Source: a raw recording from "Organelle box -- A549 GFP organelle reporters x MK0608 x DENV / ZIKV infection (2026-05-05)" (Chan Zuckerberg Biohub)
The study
Live A549 human lung adenocarcinoma cells carry one GFP organelle marker and one mCherry virus reporter. Wells combine MK-0608, an inhibitor of viral genome replication, or its solvent DMSO with no infection or dengue or Zika virus.

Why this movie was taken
It is one of 16 fields from well E2, uninfected with DMSO, a control for the MK-0608 and Zika wells with this marker. Nobody selected it for an event. Top left: GFP-SEC61B (endoplasmic reticulum). Top right: label-free phase, one plane. Bottom left: mCherry pAL17, a Zika translocation sensor; from general knowledge, not the record, such sensors are anchored in the endoplasmic reticulum and enter the nucleus once cut by viral protease. Bottom right: merge, GFP green, mCherry magenta. Spinning-disk confocal, 0.353 µm per pixel; four frames, at 0, 6, 12 and 18 h after the first, no printed clock. GFP is a maximum projection that may not span the cells' depth; how mCherry was projected is not stated. Gamma is 0.7, contrast is fixed and bright parts can saturate. Bleaching, drift and focus are uncorrected. Cells can move, divide or detach unseen between frames.

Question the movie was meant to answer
Without virus or drug, how do the cells, the SEC61B signal and the location of the sensor look over 18 h, and does anything change?

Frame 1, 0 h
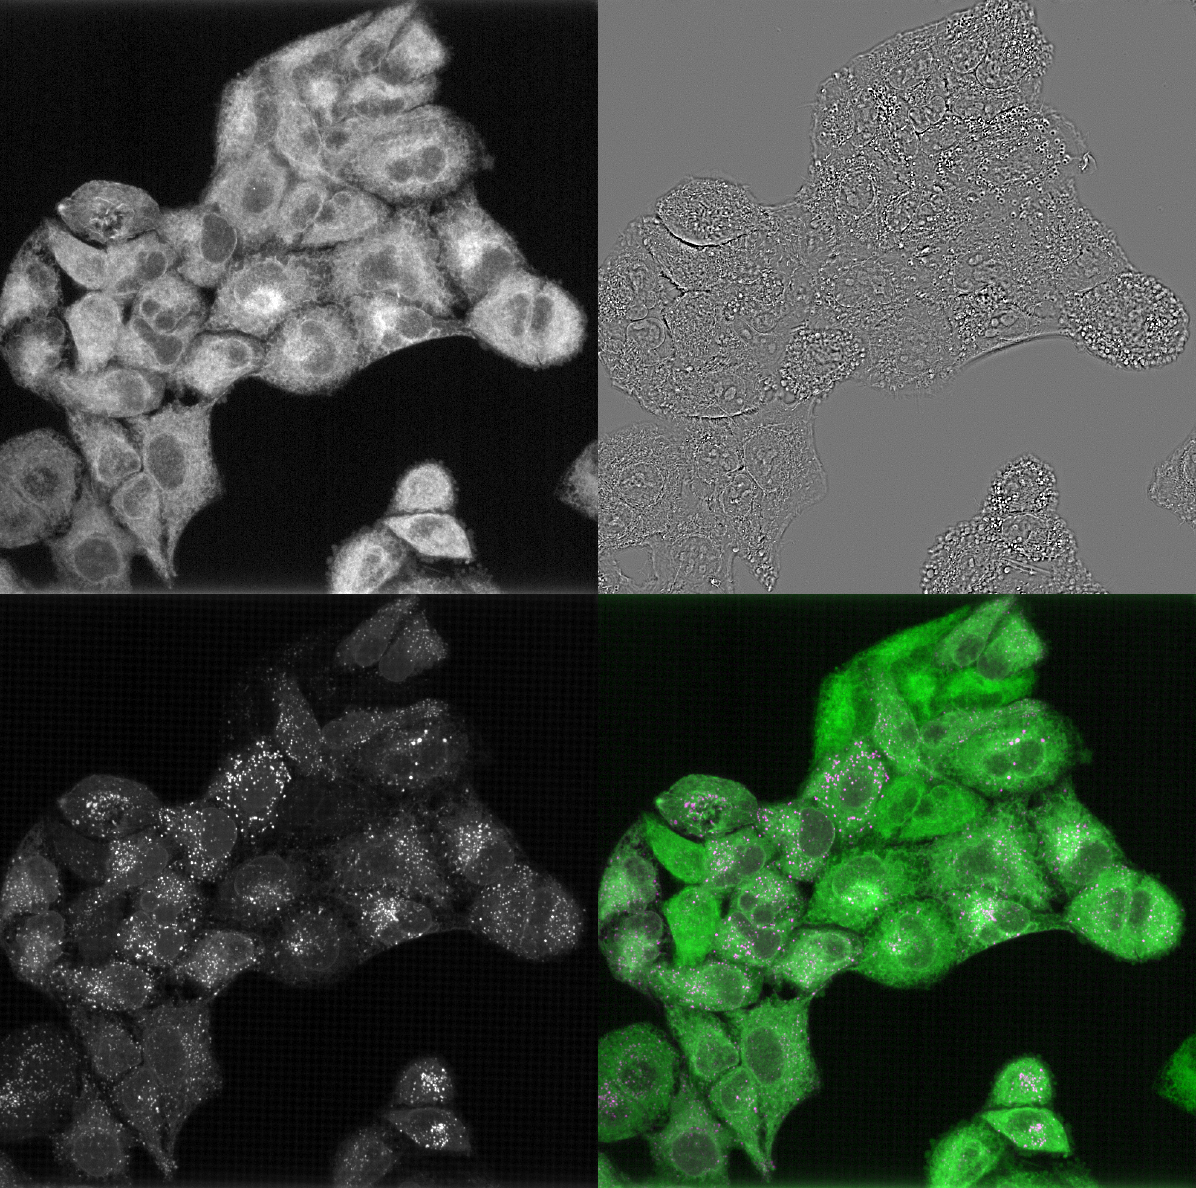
These A549 cells are an epithelial-derived carcinoma line that grows as adherent islands, and here they form a cohesive colony with open substrate around it. SEC61B is a subunit of the translocon, the channel through which new secretory and membrane proteins enter the endoplasmic reticulum. Its GFP signal outlines nuclear envelopes, is dense beside many nuclei and thins into a fine peripheral network, the layout of an intact ER.

Flaviviruses such as Zika remodel this membrane for replication, and their protease would cut the sensor, releasing mCherry to the nucleus. With neither virus nor drug, this well sets the baseline for ER shape, growth and uncut sensor.

At the start, the sensor is faint and diffuse with bright cytoplasmic puncta. Nuclei already show as faint discs, typically about as bright as their cytoplasm and often edged by a thin rim, as expected if uncut sensor also sits in the nuclear envelope. None has the strong nuclear fill that cleavage would give. The puncta are probably sensor in lysosomes, where mCherry keeps fluorescing (PMC3931630), or aggregates; no marker here distinguishes these. Several cells have SEC61B but almost no sensor, so expression is uneven and those cells report cleavage poorly or not at all.

Most cells are spread. At the colony's right tip two nuclei lie side by side, and a thin line between them runs to notches in the margin, so they are more likely two sister cells than one binucleate cell. Another cell has several nuclear profiles, plausible in this aneuploid line. One cell at the upper-left margin is rounded, shows no nuclear envelope and has coarse ER strands around central gaps. It is probably in mitosis, when the envelope breaks down and ER clears from the spindle region (PMC9066052).

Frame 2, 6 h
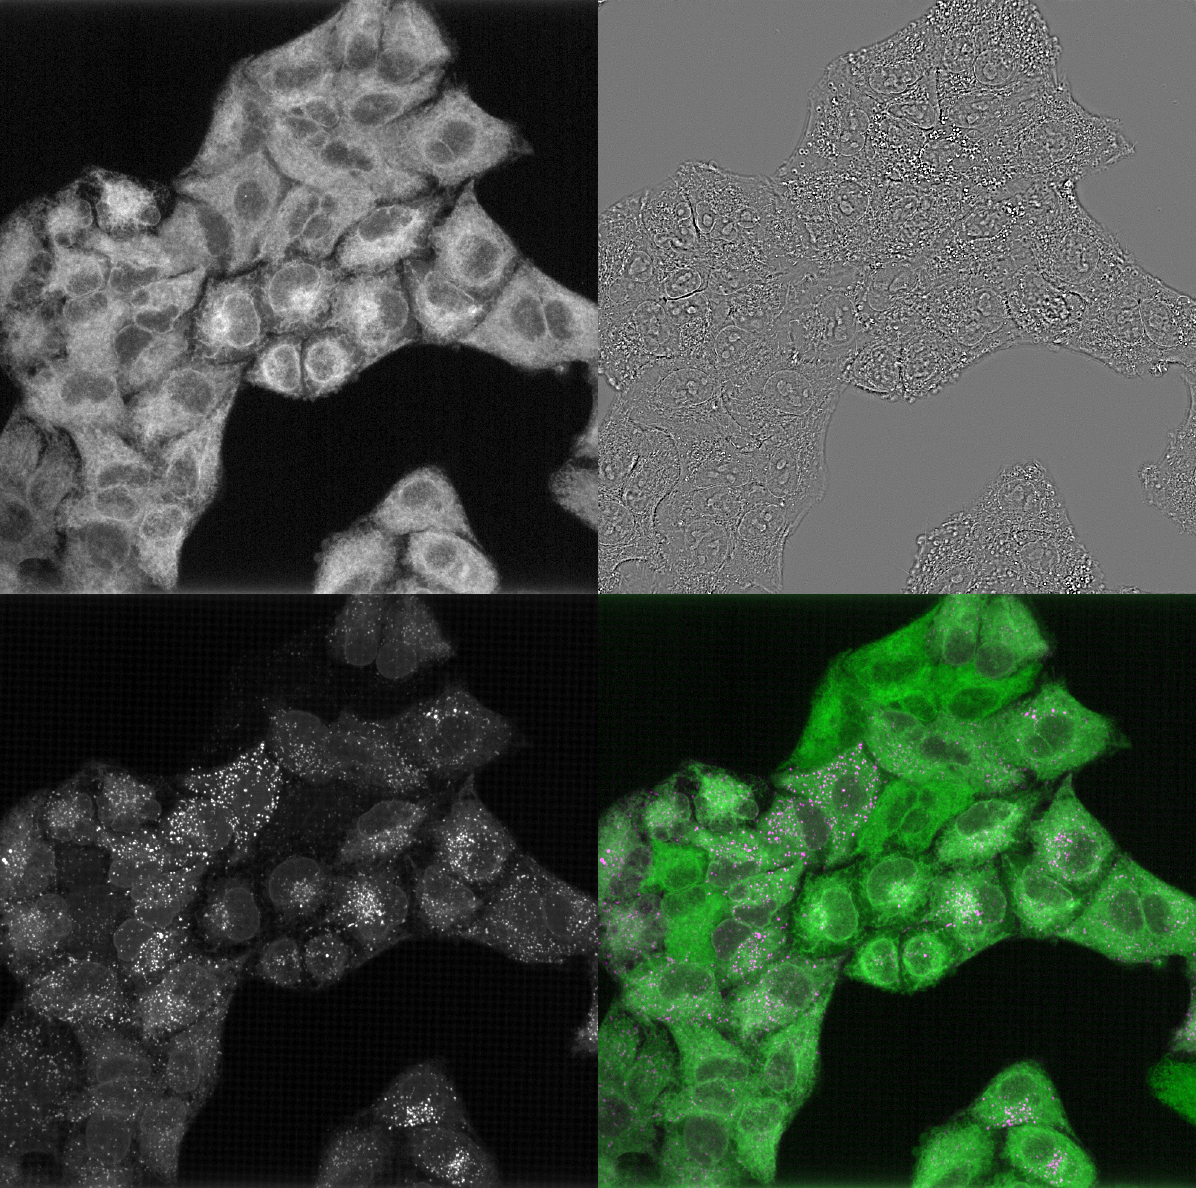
The colony is growing and spreading over these 6 h, as healthy uninfected A549 cells should; cells cover about 60% of the field, up from about 54%. The left side is more crowded, and two small, tightly apposed cells sit at the lower margin; they are probably recent daughters, though no division was caught. The thick tip at the right has flattened onto open substrate. A fine border, with a small cleft at one end, still runs between its two nuclei, which favours two closely joined sister cells, though a binucleate cell is not excluded.

The rounded coarse-ER cell is gone, and two cells with similar sensor now occupy that margin, so it probably divided. Each holds more than one small nucleus, and one has three, each with its own nucleolus, set in an arc around dense ER. Nuclei reforming around scattered chromosomes after a faulty mitosis would explain this, but the lineage was not followed.

SEC61B still marks nuclear envelopes, dense juxtanuclear ER and lacy edges, so ER organisation is maintained. Sensor puncta often cluster over that juxtanuclear zone, where lysosomes commonly gather, and sensor-poor cells remain so. Nuclei stay faint sensor discs at about the same level relative to cytoplasm as before, probably basal nuclear signal or envelope-bound sensor, marking a background that true cleavage must exceed.

A round, coarse-textured body about 10 µm across has appeared in or on the bridge of cells; it could be a vacuole, engulfed debris or an overlying dying cell.

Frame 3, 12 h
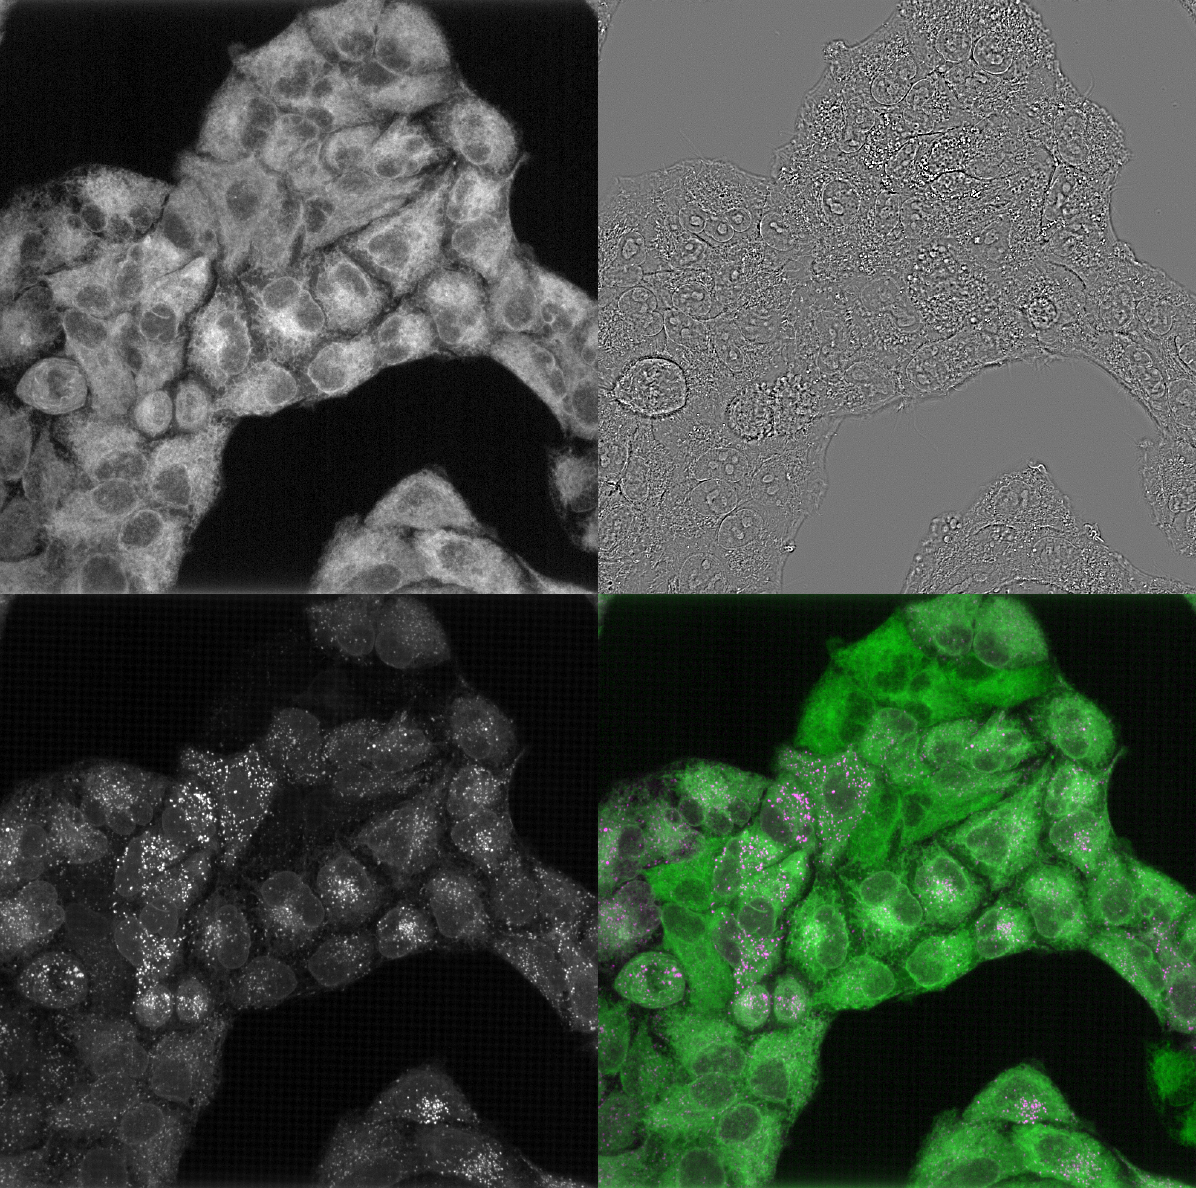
The colony kept growing and closing ranks over these 6 h, with cells now covering about 65% of the field, so uninfected cells in DMSO probably remain proliferative. More nuclei now crowd the bridge of cells toward the right, and cells line the lower margin more continuously. The small pair there at 6 h is probably the two flatter cells now at that edge, as expected of daughters respreading after division.

A new small, rounded pair at the left, with similar sensor puncta, probably reflects another recent division. Nearby, a large cell has rounded up with a sharp phase border. Its ER forms concentric layers around a bar-like gap about 11 by 5 µm that lacks both SEC61B and sensor, and no nuclear envelope is left. In other mitotic human cells ER packs around a membrane-free spindle region in just this way (PMC9066052), so this cell is very probably in mitosis, although DNA is unlabelled.

The cell with three small nuclei persists at the upper-left margin and has spread further, with each nucleus still bounded by its own SEC61B envelope, so the abnormal nuclear state outlasts the presumed division.

SEC61B retains its envelope, juxtanuclear and lacy layout in the cells that are not rounded. Sensor stays punctate and cytoplasmic, with nuclei still faint, so nothing suggests cleavage.

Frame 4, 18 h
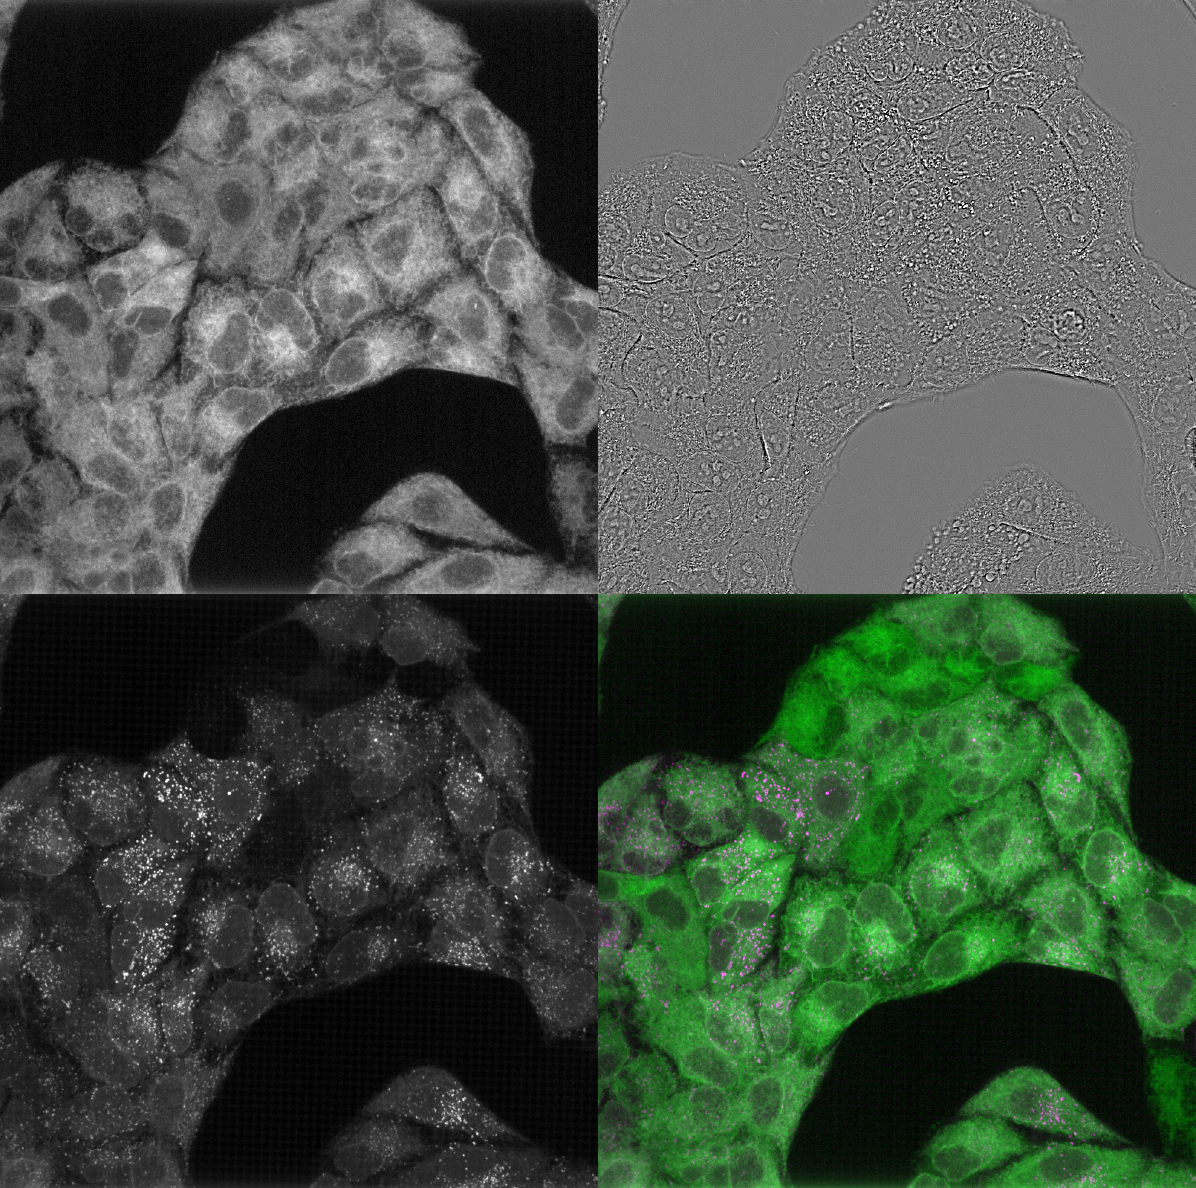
The uninfected colony keeps filling space at 18 h, by spreading and probably by division, and cells now cover about 70% of the field. The lower island now reaches the right-hand strand, narrowing the open gap. Part of the bridge's free edge, fringed with fine fibres at 12 h, is a smooth arc again, as it was at 0 h, perhaps under tension from a contractile actin cable (actin is not labelled).

Two flatter, sensor-punctate cells occupy the place of the small rounded pair, supporting the idea of respreading daughters. The large rounded cell is no longer evident and flat cells with ordinary nuclei and nucleoli fill its area; completed mitosis and respreading fits best, but its daughters cannot be identified and detachment is not excluded.

The cell with several small nuclei at the upper-left margin persists, its nuclei arranged in an arc around dense ER. Faulty segregation still fits, and it has not been promptly lethal.

SEC61B still outlines nuclear envelopes and a continuous network, without obvious collapse or coarse new ER clusters. Sensor remains mainly in cytoplasmic puncta, and nuclei are no brighter relative to cytoplasm than at 0 h, so this control shows growth and uneven expression over 18 h but no sign of sensor cleavage.

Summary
A549 cells grow as an adherent epithelial sheet. Their ER carries SEC61B, a translocon subunit, and probably anchors the sensor, which viral protease should cut. At 0 h the cells form a cohesive colony with open substrate around it, and SEC61B marks nuclear envelopes, dense juxtanuclear ER and lacy edges; one rounded upper-left cell with coarse ER and no nuclear envelope is probably in mitosis. By 6 h two cells with several small nuclei occupy its place, the thick right tip has flattened, the left side is more crowded, and a small apposed pair, probably daughters, sits at the lower margin. At 12 h another small pair appears, with a large rounded cell whose ER surrounds a membrane-free bar, very probably mitotic; by 18 h flat cells occupy both places. Cell cover rises steadily, from about 54% to 70% of the field, the bridge grows more crowded, and by 18 h the lower island meets the right-hand strand. The ER layout persists in interphase cells. Sensor stays largely in cytoplasmic puncta, perhaps lysosomal, and nuclei are faint discs throughout.

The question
Without virus or drug, the colony stays attached, spreads and becomes denser; two cells look mitotic, but no division was followed to its daughters. All four frames show continuous ER with distinct nuclear envelopes in interphase cells, and sensor mainly in cytoplasmic puncta. The changes are in crowding, cell shape and position; mean SEC61B signal falls by about 14%, which flattening or bleaching could explain. Faint nuclear discs are present from 0 h, at about the cytoplasmic level (median ratio near 0.9 in hand-picked nuclei), and do not brighten relative to cytoplasm, so the baseline is not zero but is stable. In one Zika-infected field with DMSO, many nuclei reach about four or more times their cytoplasm by 12 to 18 h, so the sensor can report infection in this cell line. The movie answers the question clearly for appearance and for the absence of strong nuclear translocation, and only partly for division. By itself it cannot show drug or virus effects; its projection also cannot separate signal inside nuclei from signal over them.

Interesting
1. A cell at the upper-left margin holds three small nuclei from 6 to 18 h, beside a similar neighbour at 6 h, where a probably mitotic cell sat at 0 h. This could be faulty mitosis, or nuclear lobulation. The nuclei are clear; the origin is plausible but lineage was not followed. Imaging labelled histone every few minutes would test it.

2. Sensor-poor cells with strong SEC61B persist as neighbouring groups at the top and centre from 0 to 18 h. Inherited silencing or loss of the sensor could explain this; persistence is clear, cause is a guess. Tracking lineages, sorting low cells and measuring transgene copies and transcripts would distinguish these.

3. A round, coarse body about 10 µm across lies in or on the bridge at 6 and 12 h, with a similar one nearby at 18 h, and is not seen at 0 h. It could be a vacuole, engulfed cell debris or an overlying dying cell. Its presence is fairly sure, its identity and continuity are not. Z-stacks with membrane, DNA and LAMP1 labels would help.

